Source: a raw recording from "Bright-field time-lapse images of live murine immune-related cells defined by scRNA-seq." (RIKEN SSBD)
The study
The depositors filmed single live mouse cells in bright field, then isolated each with an automated cell picker and assigned its type by single-cell RNA sequencing. One set covers three cell lines (T cell, leukemia, hematopoietic progenitor); the other covers primary peripheral blood mononuclear cells (CD4+ T, CD8+ T and B cells).

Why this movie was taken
It is one of many single-cell recordings pairing live images with a sequencing-defined type, and was not chosen for any event. This cell was typed as a primary blood B cell. No treatment, stimulus or control is recorded; medium, temperature and substrate are unknown. Imaging: Nikon Ti2-E, 20x objective, one focal plane, 30 frames 1 min apart (0 to 29 min). Greyscale is optical contrast and depends on focus; there is no fluorescent reporter. The field is a 32 x 32 µm crop, enlarged 4x from 100 x 100 px (0.08 µm per pixel as shown; real sampling 0.32 µm), with fixed contrast and no frames dropped or averaged. The crop appears to be re-centred on the cell in each frame (inferred), so travel across the dish cannot be read. Any other cell in view is of unknown type.

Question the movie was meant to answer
What do the shape, size, outline and internal bright-field texture of this B cell look like over 29 min, and do any of them change?

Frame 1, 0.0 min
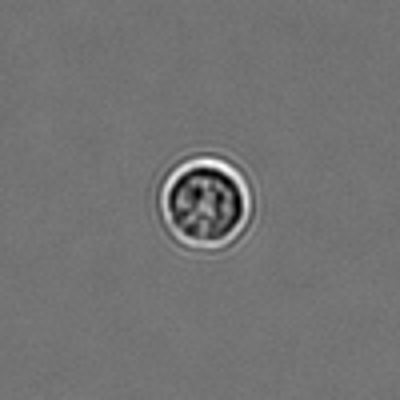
This B cell is sitting as a small, rounded, apparently resting lymphocyte: its outline is nearly circular and about 6-7 µm across, with no uropod, lamellipodium or bleb at this resolution. A blood B cell of this kind is mostly nucleus, wrapped in a thin shell of cytoplasm holding a few mitochondria and vesicles. In other studies of naive B cells, a cortical actin network tied to the membrane by ERM proteins keeps the cell round and carries short microvilli, too fine to see here. Chemokines or antigen binding the B-cell receptor can reorganise that cortex within minutes, so the cell polarises, crawls or spreads; growth into a larger blast takes many hours.

The interior is mottled with dense and lighter patches, probably condensed chromatin in the nucleus plus some organelles, but bright-field contrast depends on focus and cannot separate them. The continuous, sharp boundary suggests an intact membrane, and no neighbour touches the cell. The slight flattening along one side could be a mild cortical irregularity.

No stimulus is recorded, so the movie probes baseline behaviour: whether the cortex holds this sphere or deforms over 29 min, and whether the contents rearrange. A single frame cannot show whether the cell is adherent, motile or quiescent.

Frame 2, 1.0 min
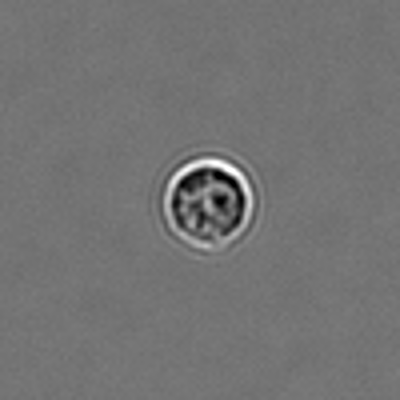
The B cell keeps its size and rounded form, but its contents present a different arrangement after one minute. The two separate dense patches of the first frame are gone from their places; a single compact one now lies off-centre, and the material under the membrane looks more broken up. Condensed chromatin is unlikely to be rebuilt this fast. More probably a loosely attached cell has rolled, its nucleus has turned, or mitochondria and vesicles have moved in the thin cytoplasm. A slight focus shift could contribute, although the similar edge contrast argues against a large one.

The cortex has also changed slightly: the flattened side now comes to a blunt corner, where the boundary is locally faint. This could be a small ruffle or weak protrusion, or an existing irregularity rotated into view. One frame cannot tell these apart, and neither polarisation nor sustained spreading is evident. Whether the corner grows or disappears will be informative.

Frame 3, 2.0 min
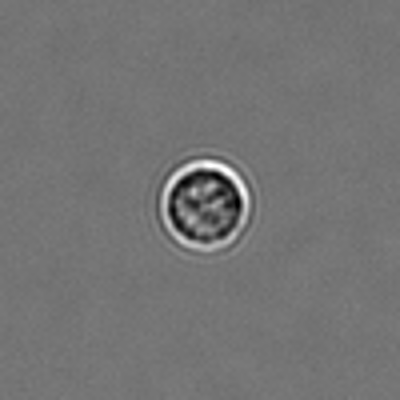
The B cell has returned to a nearly smooth circle of unchanged size, so the blunt corner did not grow into a protrusion. The faint gap in its boundary has closed, and no leading edge or uropod has formed. If the corner was a small ruffle, cortical tension and actin turnover could have pulled it back within a minute. If it was a fixed irregularity, the cell has turned it out of view.

The contents are rearranged again: the compact off-centre patch is no longer recognisable, and several smaller dense patches lie among lighter ones, inside a more even dense margin. Because interior and outline changed together, rolling of a weakly attached cell, probably by passive drift, is a simple explanation, but nothing can be tracked between frames to prove it. Nuclear turning, organelle movement or a small focus change remain possible. The persistent roundness gives no sign of sustained polarisation or spreading so far.

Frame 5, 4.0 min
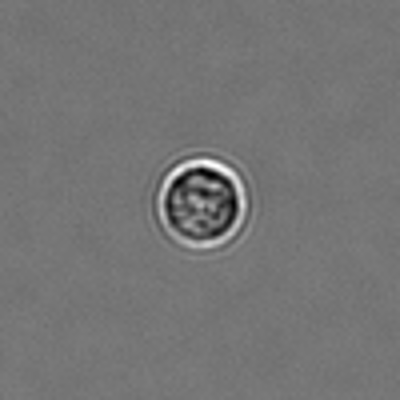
The B cell is still holding its resting sphere while the view of its contents keeps changing. Its diameter is unchanged, with no sustained protrusion, spreading or uropod. One side now looks faintly angular, like the irregularity seen in the first two minutes, but it was absent a minute earlier and is too slight to call a cortical response.

Inside, a small light spot near one margin appeared and was gone within a minute, whereas a dense patch just off-centre may have persisted between the last two frames. If it is the same structure, the contents turned only partly in that minute. Passive tumbling could do this without motor activity: by a rough estimate, Brownian rotation turns a free sphere this size by tens of degrees per minute in a watery medium, though less near a surface. This fits a weakly attached cell, but organelle movement and slight focus changes remain possible.

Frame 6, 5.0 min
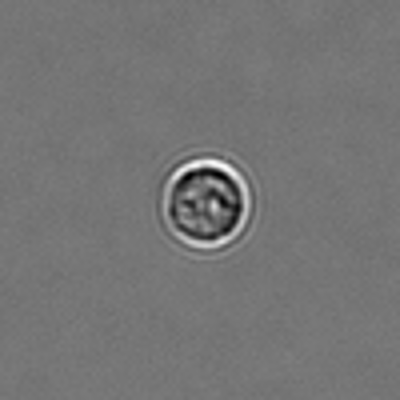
The B cell is keeping its rounded shape and size while its contents again take on a different pattern. The faint angularity of one side a minute ago has smoothed out, so the cortex still shows no lasting deformation, leading edge or uropod.

Inside, the scattered small patches have given way to a curved dense band that runs from near the centre to the margin, cupping a light spot, with a smaller dense patch on the opposite side. The off-centre dense patch that seemed to persist until 4 min can no longer be identified with confidence; it may have become part of the band. In lymphocytes generally, the centrosome, Golgi and many mitochondria gather beside a shallow nuclear indentation, so this lopsided view could be that region turning into focus, but that is a guess. Tumbling still explains the change without activation, though organelle movement or a small focus shift could also produce it.

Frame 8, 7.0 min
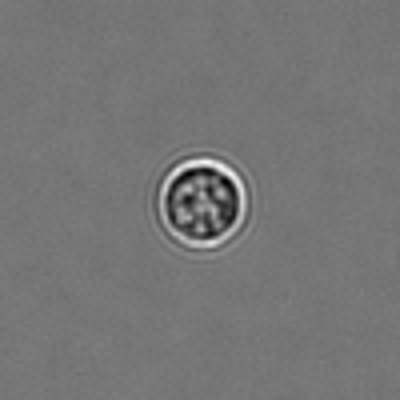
The B cell has turned back to the face it showed at the start, so its contents have kept their arrangement while the view of them kept changing. The dense clumps separated by light patches around a paler centre are the layout of 0 min turned by about 40°. The dense margin follows the same turn, and so do the slight irregularities of the outline. That fits rotation of the whole cell, and neither a rebuilt interior nor a focus change would restore an old pattern at a new angle. The intermediate views were then probably other faces of the same cell, though each cannot be traced.

The curved dense band and the light spot it cupped were gone within a minute, so they give no support to a stable centrosome-Golgi region in view, although such a region could have turned away. A slight notch in the margin at 6 min has also smoothed out, so it gives no evidence of a lasting cortical response.

In fixed lymphocytes, compact heterochromatin gathers in clumps at the nuclear envelope, so this stable face may be mostly nucleus, but overlapping organelles can produce similar mottling. Nothing yet indicates polarisation, spreading or growth.

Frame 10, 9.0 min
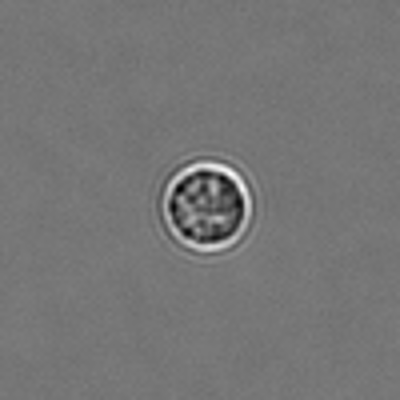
The B cell shows no sign of settling: its cortex holds the same near-circle, with no measurable change in size, while its contents present new views as fast as in the first minutes. The clumps around a paler centre gave way within a minute to slanting dense and light streaks. A minute later these were replaced by finer mottling, a thin dense line across the middle and several compact dense spots along the margin.

Those spots could be heterochromatin at the nuclear envelope or mitochondria in the thin cytoplasmic rim, which nearly coincide in a cell so filled by its nucleus. Chromatin clumps need not be spread evenly around a nucleus, so losing the paler centre as the cell tilts says little for or against a nuclear identity.

Because the opening face had come back intact by 7 min, tumbling is a better explanation here than free reshuffling of organelles, although these two particular views cannot be matched to earlier ones. Its undiminished pace suggests that the cell has not formed firm adhesions, which would hold it in one orientation. Small organelle movements may add to the change.

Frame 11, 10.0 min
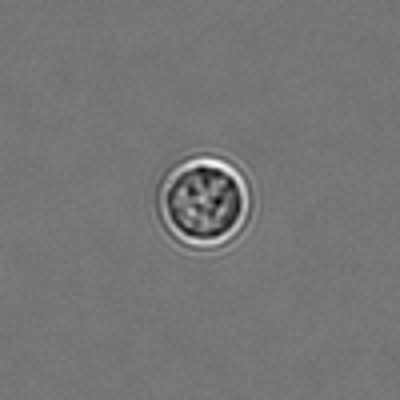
The B cell again keeps its round outline, with no clear change in size, while its contents take a new layout, so the cortex still shows no sign of polarising or spreading. The compact dense spots along one side of the margin have given way to a more even rim, the thin line across the middle is gone, and a new dense patch lies just off-centre.

Two neighbouring dense patches may be the same structures as a minute ago, displaced by a small turn, but the layout as a whole matches its predecessor no better than unrelated views of this cell do. A small turn in the image plane is therefore not supported. A larger tilt about another axis, carrying the marginal spots out of focus, would fit better; organelles moving independently could contribute.

The boundary has a slight break on one side. It lies beside a stretch that looks dimmer in most frames whatever face the cell presents, so part of this weakness is probably optical and it is not evidence of a ruffle or membrane damage.

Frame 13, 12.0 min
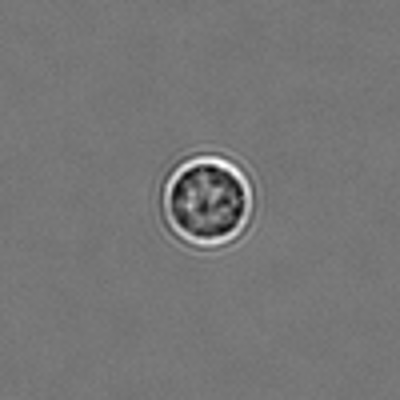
The B cell closes the interval as a smooth, near-circular body with no clear change in size, so its cortex still shows no polarisation or spreading. The break in its boundary at 10 min became a weak, slightly flattened stretch close by at 11 min, drawn in by less than 0.2 µm, and was smooth by 12 min. That short course argues against lasting membrane damage or a growing ruffle.

The contents changed layout twice. At 11 min the dense rim was lopsided, thick along one side and weak on the opposite side, with a dense spot ringed by lighter material and a slanting dense band between them. By 12 min the rim was nearly even again, and dense patches lay near the centre and toward one margin. An off-centre nucleus, with cytoplasm thicker on one side, could produce such a view as the cell tilts, but this is a guess: the weak side coincides with the side on which the margin is dimmer in most frames, so uneven lighting could exaggerate it. Neither layout can be followed from the one before.

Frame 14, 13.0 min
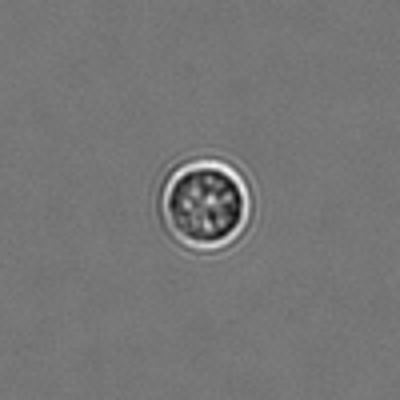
The B cell is still holding its round shape and size, with no polarity or spreading, while its contents now look more granular. About half a dozen compact light spots stand out among denser material, with one dense patch just off-centre, inside a smoother dense margin. They could be small vesicles or lipid droplets, or lighter gaps between chromatin clumps. New vesicles need not have formed: tilting could bring existing ones into the focal plane, and the slightly softer edge leaves room for a small focus change.

Two neighbouring light spots toward one side may be the pair seen there a minute ago, shifted together by roughly 20° around the cell's centre. The dense patch near the centre does not fit the same turn, so pure in-plane rotation again fails to explain everything. Tilting in three dimensions, or organelles moving past the nucleus, remains possible. Whether the spots persist will help separate a real structure from a passing optical view.

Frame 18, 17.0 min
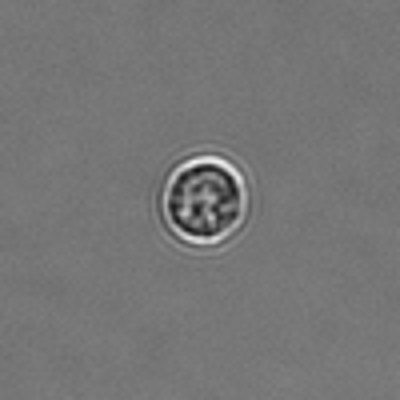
The B cell has turned its opening face into view again: at 15 min its interior repeats the layout of 0 and 7 min, now turned about 25° from the first view, in the sense opposite to the 40° turn at 7 min. The dense rim repeats at the same angle. An arrangement that survives 15 min and reappears at three angles is stable, so tumbling of the cell accounts for these views better than reshuffled organelles or focus.

Between these views the pattern was less traceable. The compact light spots of 13 min did not persist as a recognisable group; a slanting dense patch lay near the centre at 14 min and a rounder one farther out at 15 min. If these are the same structure, its outward shift of well under 1 µm would fit a small tilt. A granular view followed at 16 min, then a light arc along part of the margin, possibly cytoplasm between nucleus and cortex, but this is a guess.

At 17 min the outline is slightly oval, about 5% longer than wide. One side is flattened into a shallow facet, with a weaker boundary beside it. Cortical tension may have relaxed locally, or a flatter profile of the cell may have turned into view. There is no pole or spreading.

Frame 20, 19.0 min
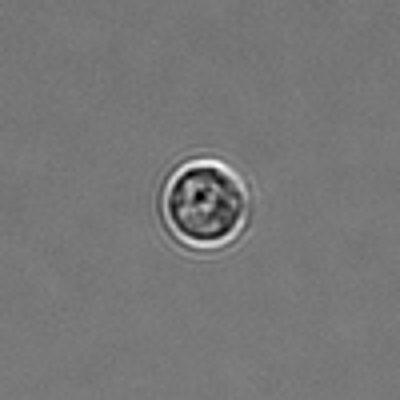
The B cell has not polarised, but its cortex shows another brief, local departure from the sphere. The facet seen at 17 min had softened a minute later, leaving the cell slightly oval. By 19 min part of the margin is flattened and meets the rest at a blunt corner, where the boundary is very faint. A small ruffle or local cortical relaxation could do this. A fixed irregularity tilting in and out of view could too, and that gains weight in a cell already seen to turn its opening face back into view.

Inside, scattered patches gave way to one very compact dense spot near the centre, with a light streak running toward the corner side. A compact spot and a blunt, faint corner also appeared together at 1 min, but the two layouts as a whole match too weakly to show that the same face has returned. The spot could be a chromatin clump or an organelle; its sudden darkness may partly reflect focus.

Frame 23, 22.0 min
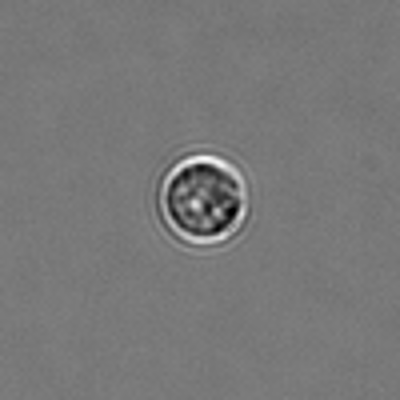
The B cell made one turn slow enough to follow: between 19 and 20 min its interior, dense rim and outline all moved round together by about 15°. The compact dense spot, its light neighbours and the flattened side kept their places relative to one another, so this was rotation of the whole cell, nucleus and cortex together. That includes the flattened side, which for this minute behaved as a fixed part of the cell surface.

After that the link was lost. At 21 min the compact spot had gone, the texture was weaker, and a small light notch interrupted the dense margin on the same side; a weaker gap remains nearby at 22 min, beside a very dense marginal patch. A local indentation, a small ruffle or a vesicle under the membrane could do this. No protrusion has grown from it, so activation is not indicated.

The layouts at 20, 21 and 22 min match one another no better than unrelated views do. The slow minute may reflect a brief weak contact with the substrate or simply chance in a random tumble, and it does not show firm adhesion.

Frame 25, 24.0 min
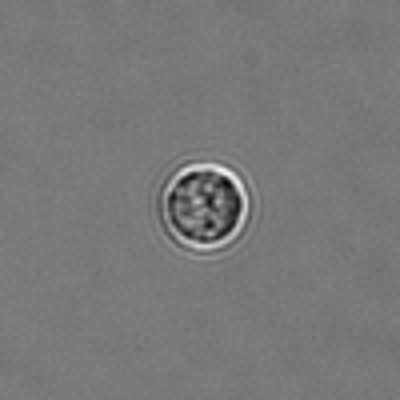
The B cell has regained an almost smooth circle, so the irregular side that lasted from 19 to 22 min did not become a protrusion or a pole. Its marginal gap had closed by 23 min, leaving a nearly continuous dense rim. Cortical tension and actin turnover could have erased a shallow indentation or ruffle that quickly, or the cell could have tilted a fixed irregularity out of view. By 24 min a faint angle lies on the opposite side, no larger than earlier brief ones. The apparent diameter is about 2% below the starting value, a difference that a small focus drift could produce.

The contents changed at each minute. The light spots and very dense marginal patch gave way to finer, weaker mottling, then to two compact dense patches, one near the centre and one toward the margin. None can be followed with confidence, so the slow turn seen from 19 to 20 min was not the start of a settled contact. Continued tumbling, now too large per minute to trace, is the simplest reading; organelle movement or focus could contribute.

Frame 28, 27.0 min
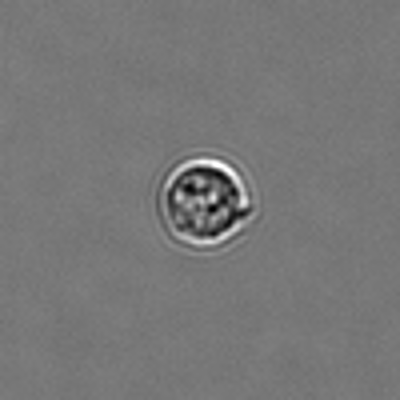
The B cell shows its first distinct projection: a dense, pointed process reaching roughly 1 µm beyond the margin at 27 min. The cell was still nearly circular at 25 and 26 min, so the process came into view within a minute. The rest of the body keeps its size, but the cortex on one side of the process runs nearly straight into it, as if drawn out to a point. That suggests a continuous part of the cell more than stuck debris, though a small adhering particle cannot be excluded.

Local actin polymerisation could push out such a spike, or a membrane attachment to the substrate could pull it as the cell moves. A bleb would usually be rounder and paler. A tumbling cell could also have swung an existing projection to its edge. But this cell has presented many faces in 27 min, and a lasting process of this length should have reached the edge more than once, so a newly formed one is somewhat more likely.

The contents took a new layout every minute again. One frame of a narrow process does not show polarisation or activation.

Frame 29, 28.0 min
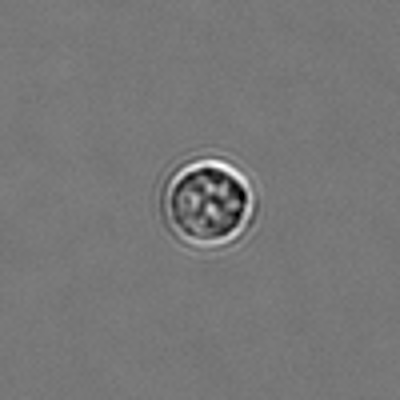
The B cell no longer shows the pointed process: within a minute its margin has closed into a continuous rim, with body size unchanged. A thin actin-based spike can retract this fast, and a membrane tether that lost its hold could recoil faster still. Alternatively, a tumbling cell could have swung the projection above or below the focal plane, or a stuck particle could have come away. The closed rim gives no sign of membrane damage or of a growing pole.

A slight trace may remain. A blunt corner, about 0.2 µm proud of the circle, with a very dense patch beneath it now lies roughly 20-35° around the margin from where the process stood, beside a flattened stretch of cortex. This could be the base of the process, turned and partly withdrawn, but that is a guess, because the interior layout does not match that of a minute ago at any turn. A process seen in only one frame is not evidence of activation or polarisation.

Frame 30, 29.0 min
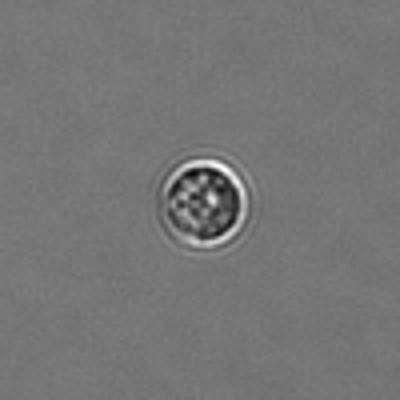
The B cell ends the movie as it began, rounded, with no pole, spreading or growing process. Its apparent diameter is about 6.4 µm against 6.5 µm at the start, a slow decline of some 2%; slight shrinkage is possible, but a small focus drift would do the same. The blunt corner and the very dense patch beneath it at 28 min are gone, so the link I guessed to the pointed process gains no support. The margin is very faint on one side, with a slight step nearby, but this side has looked dimmer through most of the movie whichever face was in view, so the faintness is largely optical and does not indicate membrane damage.

The contents look granular, as at 13 and 16 min, but the three layouts do not match at any turn, so this is a similar texture and not a returning face.

Over 29 min, then, the cell kept its round form while its visible interior changed almost every minute. The return of one layout at 0, 7 and 15 min, and the joint 15° turn of contents and margin from 19 to 20 min, make tumbling of an unpolarised, weakly held cell the best-supported cause. Views that match no other could still include organelle movement or focus, and roundness alone cannot prove quiescence.

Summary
This blood B cell held a resting-type shape for 29 min while it turned over. In other studies of B cells, cortical actin linked to the membrane by ERM proteins, with myosin-2 pulling on it, provides cortical tension (PMC6333714), which would keep a cell round. Here the cell stayed near-circular and about 6.5 µm across, and never spread or formed a lasting leading edge or uropod.

The margin departed from the circle only locally and briefly: a blunt corner at 1 min, a facet and slight ovality at 17 min, an irregular side from 19 to 22 min, and a pointed process of roughly 1 µm at 27 min that was gone by 28 min.

The visible interior changed almost every minute, but its arrangement was not lost. The layout of 0 min came back at 7 min, turned about 40°, and at 15 min, turned about 25° the other way. From 19 to 20 min interior, dense rim and outline turned together by about 15°. The contents were therefore stable for at least 15 min, and rotation of the whole, weakly held cell explains these views better than moving organelles or focus. Passive tumbling would be fast enough, but what drives the turning is not shown.

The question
The movie answers the descriptive question clearly and the cause in part. Overall roundness did not change lastingly (0, 12, 29 min). Apparent diameter fell slowly by about 2%, too little to separate real shrinkage from focus drift. The outline changed slightly and reversibly, most plainly at 19-22 and 27 min. Internal texture changed strongly from minute to minute without progress toward a new state, and the same face recurred at 0, 7 and 15 min.

One focal plane, 0.32 µm sampling and one-minute gaps leave most single steps untraceable, and they cannot identify nucleus or organelles. Re-centring hides travel, and one side of the margin looks dimmer in most frames for optical reasons. Other B cells in this dataset differ: one also stayed rounded, but two others repeatedly deformed and extended processes. A CD4+ T cell from the same plate also stayed round with changing contents. This behaviour is therefore neither universal among the B cells nor specific to them, and quiescence cannot be established.

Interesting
1. One interior layout returned at 0, 7 and 15 min at different angles, its dense rim turning with it. This suggests a nearly rigid nucleus and cortex tumbling together in a weakly adherent cell; high confidence that the face recurs, moderate that all the other views are tumbling too. Faster z-stacks with nuclear and mitochondrial dyes, plus a small surface-bound bead, would test this. Fixed, unattached cells would show the passive rate.

2. A pointed process appeared at 27 min and was gone at 28 min. It could be an actin spike, a membrane tether, a stuck particle or a lasting projection turned into view; the last is less likely, because a tumbling cell should have shown it more than once. I am confident it was there, but not of its nature. Membrane and F-actin labels at seconds per frame, with and without latrunculin, would help.

3. At 19 and 20 min a flattened side of the outline turned with the contents. That irregularity may be a fixed feature of the cell surface and not a ruffle; low to moderate confidence, because it was lost from view soon after 22 min. Three-dimensional membrane imaging would show whether the same flat patch persists as the cell turns.

